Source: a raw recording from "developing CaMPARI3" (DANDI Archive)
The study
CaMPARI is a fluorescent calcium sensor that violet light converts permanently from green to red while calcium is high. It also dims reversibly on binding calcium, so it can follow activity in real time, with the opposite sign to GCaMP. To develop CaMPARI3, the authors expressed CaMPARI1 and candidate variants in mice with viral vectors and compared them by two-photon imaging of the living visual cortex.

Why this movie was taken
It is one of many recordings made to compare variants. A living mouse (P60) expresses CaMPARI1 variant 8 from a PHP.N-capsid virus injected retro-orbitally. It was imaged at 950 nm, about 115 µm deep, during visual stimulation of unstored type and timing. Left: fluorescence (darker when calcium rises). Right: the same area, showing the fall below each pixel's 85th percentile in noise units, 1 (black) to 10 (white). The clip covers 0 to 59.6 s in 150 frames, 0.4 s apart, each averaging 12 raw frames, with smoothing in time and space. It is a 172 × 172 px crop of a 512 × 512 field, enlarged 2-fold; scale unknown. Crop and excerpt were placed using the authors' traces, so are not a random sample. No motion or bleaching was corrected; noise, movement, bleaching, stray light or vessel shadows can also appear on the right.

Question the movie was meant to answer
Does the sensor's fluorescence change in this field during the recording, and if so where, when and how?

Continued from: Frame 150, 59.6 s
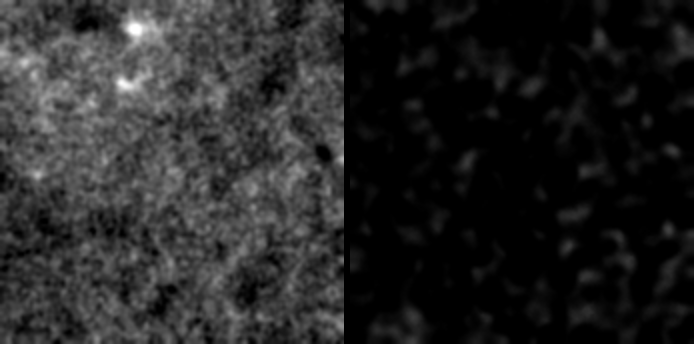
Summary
When visual cortex neurons fire or receive strong input, calcium enters their cell bodies and processes and binds the CaMPARI sensor, which dims; pumps and exchangers then clear the calcium and fluorescence recovers. Over 59.6 s this neuropil dimmed and recovered as a whole, again and again. It started low, brightened by 4.8 s, then dipped near 7.0-9.1, 15.4-18.8, 23.4-27 (shallow), 30.9-35.3, 38.0-43.1, 45.5-51.0 and 55.2-59.2 s. The dips were about 1-2% of the recorded signal, and their onsets averaged 8 s apart. Bright periods came near 4.4-6.0, 19.6-22.8, 36.8 and 53.2 s. Compact patches and partial rings, such as those at 34.4 and 47.6 s, faded or changed shape without outlining a cell or process. A presumed cell between two bright spots showed no dimming of its own. Its rim and the vessel-like areas kept their places throughout, so tissue movement does not explain the dips.

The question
The movie answers the question in part. Fluorescence does change: the whole field falls and recovers about every 8 s, often within a second at each edge. An 8-s rhythm accounts for about 60% of the field's variation, and another recording of the same mouse, 100 µm deep, dims with nearly the same period and phase relative to the start of recording. Related CaMPARI work used gratings of 4 s followed by 4 or 8 s of gray (PMC9871923). A stimulus-locked response is therefore likely, although the stimulus times are not stored. Whether it is calcium is less certain. Neuropil in visual cortex does respond to gratings reliably and coherently (PMC5519560), but calcium-insensitive GFP also dims during gratings as blood absorption changes (PMC12119086). The dips were only slightly larger in brighter tissue, and several changed nearly as fast as the smoothing allows, faster than purified CaMPARI1 releases calcium (PMC6202339), so stray screen light may contribute. Local patches were no stronger than random ones. A cell-sized dip of about 5% lasting 4 s could have been missed. There was no lasting loss of brightness.

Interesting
1. The paired bright spots probably belong to one cell, with a partial cytoplasmic rim around a sensor-poor nucleus that persists through the recording. It could be a quiet neuron, a glial cell or neighbouring autofluorescent granules. Confidence is moderate for the rim and low for the cell type. A depth stack, a nuclear marker and spectral imaging would separate these.

2. The 8-s rhythm may be the neuropil's visual response. Vessel dilation or screen light locked to the same stimulus would share its timing. I am confident of the rhythm and only moderately confident that neurons cause it. Record stimulus times, a calcium-insensitive fluorophore, and a run with the screen on but the eye covered.

3. Recovery was step-like after some dips (34.4-35.6 s) and gradual after another (48.4-53.2 s). This could reflect how long different inputs, such as gratings of different direction, keep calcium raised, or two overlapping causes, one fast and optical and one slow. Confidence is low. Averaging many trials by stimulus direction, with the 12-frame averaging removed, would distinguish them.

